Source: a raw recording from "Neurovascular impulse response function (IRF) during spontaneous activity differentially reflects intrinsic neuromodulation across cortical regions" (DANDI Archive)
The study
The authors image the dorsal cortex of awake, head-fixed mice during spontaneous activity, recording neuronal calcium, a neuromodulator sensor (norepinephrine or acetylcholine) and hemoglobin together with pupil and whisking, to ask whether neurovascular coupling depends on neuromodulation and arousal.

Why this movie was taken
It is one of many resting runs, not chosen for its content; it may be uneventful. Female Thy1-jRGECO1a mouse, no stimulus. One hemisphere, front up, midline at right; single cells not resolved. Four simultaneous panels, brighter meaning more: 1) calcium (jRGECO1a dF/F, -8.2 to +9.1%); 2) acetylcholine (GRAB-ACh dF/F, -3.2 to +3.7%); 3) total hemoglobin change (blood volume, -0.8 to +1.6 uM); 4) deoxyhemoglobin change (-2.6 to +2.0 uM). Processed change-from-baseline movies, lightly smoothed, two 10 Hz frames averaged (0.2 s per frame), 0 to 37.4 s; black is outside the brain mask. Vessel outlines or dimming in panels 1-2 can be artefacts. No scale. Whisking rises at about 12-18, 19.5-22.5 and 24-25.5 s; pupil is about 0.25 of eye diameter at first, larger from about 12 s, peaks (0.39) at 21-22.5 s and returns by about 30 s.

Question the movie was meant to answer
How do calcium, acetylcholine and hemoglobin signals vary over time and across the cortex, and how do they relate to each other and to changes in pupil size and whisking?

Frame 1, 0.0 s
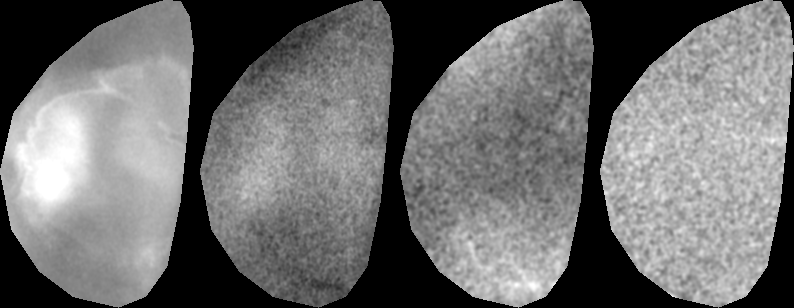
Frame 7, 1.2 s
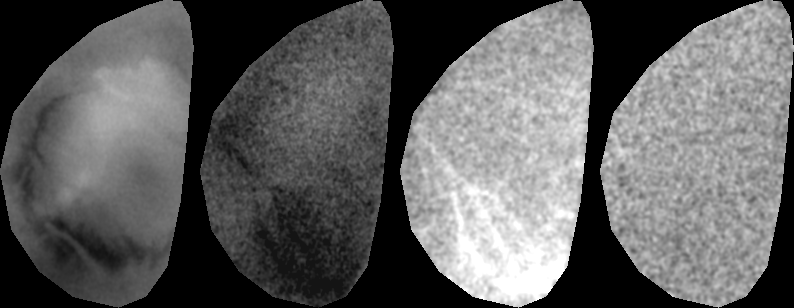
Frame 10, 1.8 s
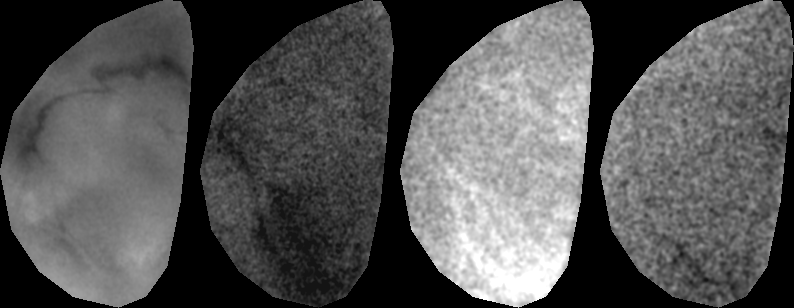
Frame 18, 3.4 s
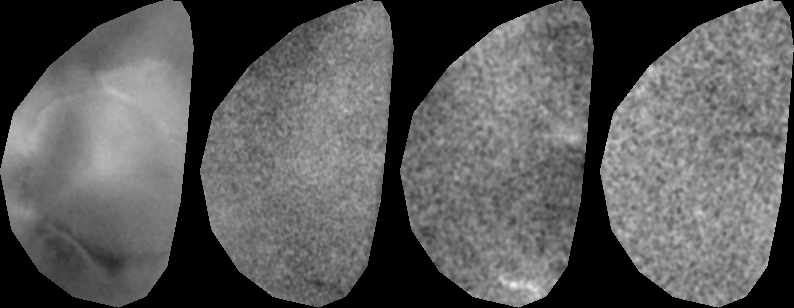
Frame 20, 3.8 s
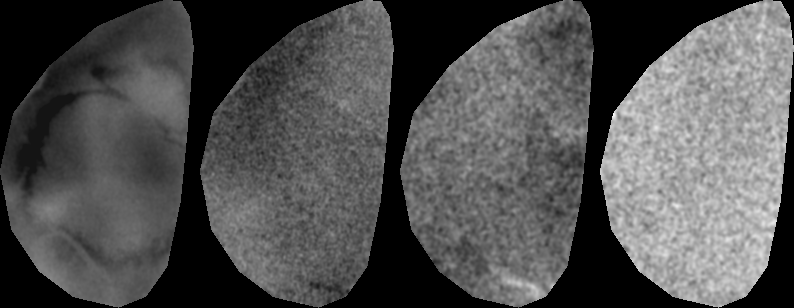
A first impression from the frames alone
Brief posterior firing at rest goes with a very large blood-volume rise; longer posterolateral firing during whisking yields almost none. Frames: the opening resting bursts (notes: 0.4-0.6 s) are followed by the strongest posterior total-hemoglobin rise in the run, with sharp arteries at 1.0-1.2 s. Posterolateral calcium is then strong from 13.4 to 14.8 s and still visible at 16.0 s, yet posterolateral total hemoglobin is not raised at 14.8, 16.0 or 17.0 s. At rest again, lateral firing at 30.8 s is followed by a clear lateral rise at 33.0 s. Inference: the vascular gain per unit calcium may be lower during arousal, for example through noradrenergic tone, which is the study's central question. Limits: blood volume was already high at 0 s after unseen activity, and the two posterior sites only partly overlap.

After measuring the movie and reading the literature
Local blood response to activity persists during whisking
In one mouse the back cortex seemed to draw much less blood when active during whisking than at rest, but the resting surge was already under way and spread over the whole imaged hemisphere, and, compared place by place, blood volume followed local activity to a similar degree in both states.

Not run, and needed for any general claim: whole runs, norepinephrine-sensor mice, repeated size-matched bursts, and frames before the clip. What follows is one clip, with four others as partial checks.

The pictures were read correctly in part. Posterior calcium peaks at 0.4-0.6 s and posterior blood volume is then the highest of the clip; at 13.4-15.4 s posterior calcium is sustained while blood volume stays near zero. Per unit calcium the first whisking bout does look vascularly weak.

Three measurements undo the comparison. The opening surge is hemispheric: 94 of 94 tiles rise, including medial cortex whose calcium fell, and the posterior excess was already present at 0 s. Whisking does not abolish the response: posterior volume rises 0.60, 1.09 and 0.91 uM in three arousal episodes, against 0.84 at the opening, and deoxyhemoglobin falls further. Local coupling persists: with the hemisphere mean removed, blood volume follows calcium about 1.2 s later with slope 0.079 in quiet and 0.083 in arousal, 28 of 94 tiles being lower with whisking. A simulated halving of the gain would have been detected. Other treatments give posterior or overall reductions of 10-15%, which remain possible.

The other movies do not make this a rule. The total slope falls with whisking in the same mouse's other run only (1 of 4). Local slopes are method-dependent in other mice: one has a halved posterior slope with whisking, another a lower slope when the global is regressed out rather than subtracted.

Cause is untested. Frontal volume drops while frontal calcium and acetylcholine rise, as noradrenergic constriction could do, but this mouse reports acetylcholine.

Processing could contribute. The clip begins in mid-surge, so the excerpt itself creates an event without a baseline. Display limits clip up to 40% of posterior volume pixels at the opening peak, which understates it. Two-frame averaging and smoothing are too fine to create a 1 s surge. Subtracting a hemisphere mean forces local signals to sum to zero. Haemodynamic correction may deepen the calcium dips; it does not explain coupling at a 1.2 s lag.

The idea that calcium alone fails to predict haemodynamics in high arousal is in the dataset's abstract. Local and global, pupil-linked haemodynamic parts are in PMC4922613. The source paper was not found. I conclude: observation partly right, lower-gain inference not supported, little left as new.

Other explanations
1) Lower local vascular gain in arousal (the finding's inference), about 0.1. For: bout 1 HbT is small for its calcium; small decreases in some splits; other2's posterior slope halves. Against: near-equal local slopes in this clip, HbT rise of 1.09 uM near peak pupil, larger HbR fall.
2) Global constriction opposing a preserved local response, about 0.4 as a contributor. For: frontal HbT falls 0.7-0.8 uM from baseline while calcium and ACh rise; proposed in the source abstract. Against: HbT rises hemisphere-wide in bout 2. NE was not measured in this mouse, so untested.
3) Opening crest is the tail of unseen activity or a low-arousal dilation, about 0.6 as its source. For: HbT already raised at 0 s, small pupil, no comparable rise after the 4.2 and 6.8 s lateral bursts (a check traces). Untested: needs frames before 4137 and sleep scoring.
4) Optical artefact, about 0.05. Haemodynamic residue may deepen calcium and ACh dips at 1.2-1.8 s; local correlation is 0.04 at lag 0 and peaks at 1.2 s (0.42), so it does not make the lagged coupling.
5) Flow rises without net volume in whisking: suggested by the HbR fall, flow not measured.

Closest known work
Nearest: PMC4922613 (Pisauro 2016; opened, keyword passages): awake mouse visual cortex haemodynamics split into local and large global parts, the global correlated with pupil, noradrenergic tone suggested. Same: decomposition, global dominance. Differs: visual stimuli, no calcium, no arousal-split gain. Left as new: only the measured local calcium-to-HbT slope by arousal, in short clips.
PMC7758068 (Turner 2020; opened, passages): NREM and REM HbT rises 2-5 times sensory-evoked ones; coupling depends on arousal. Differs: electrophysiology, scored sleep.
PMC10923894 (opened, passages): noradrenergic input changes functional hyperaemia in both directions. Differs: two-photon, sensory stimulation.
PMC11177117 (opened, passages): instrument for jRGECO1a, ACh, HbO, HbR.

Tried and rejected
FIR kernels per tile: sums 0.024 (low) and 0.007 (high), unstable on 10-15 s and mixed with the global signal. Single-event gain ratio: rejected, 0.2 s raised baseline at the opening. Generalising 'local slope not lower in any clip': held for mean-subtracted slope by whisking at 0.6-1.8 s (5 of 5 clips) but failed on checks in a check: by pupil it is lower in other5 (0.143 to 0.137), by regress-out lower in other3 (0.373 to 0.158), posterior lower in other2 (0.133 to 0.068, and 0.133 to 0.049 by pupil). Regress-out by pupil is lower in main, other6 and other3. Could not run: full runs, NE mice, size-matched repeated bursts (the 37.4 s posterior burst is cut off), frames before the clip.

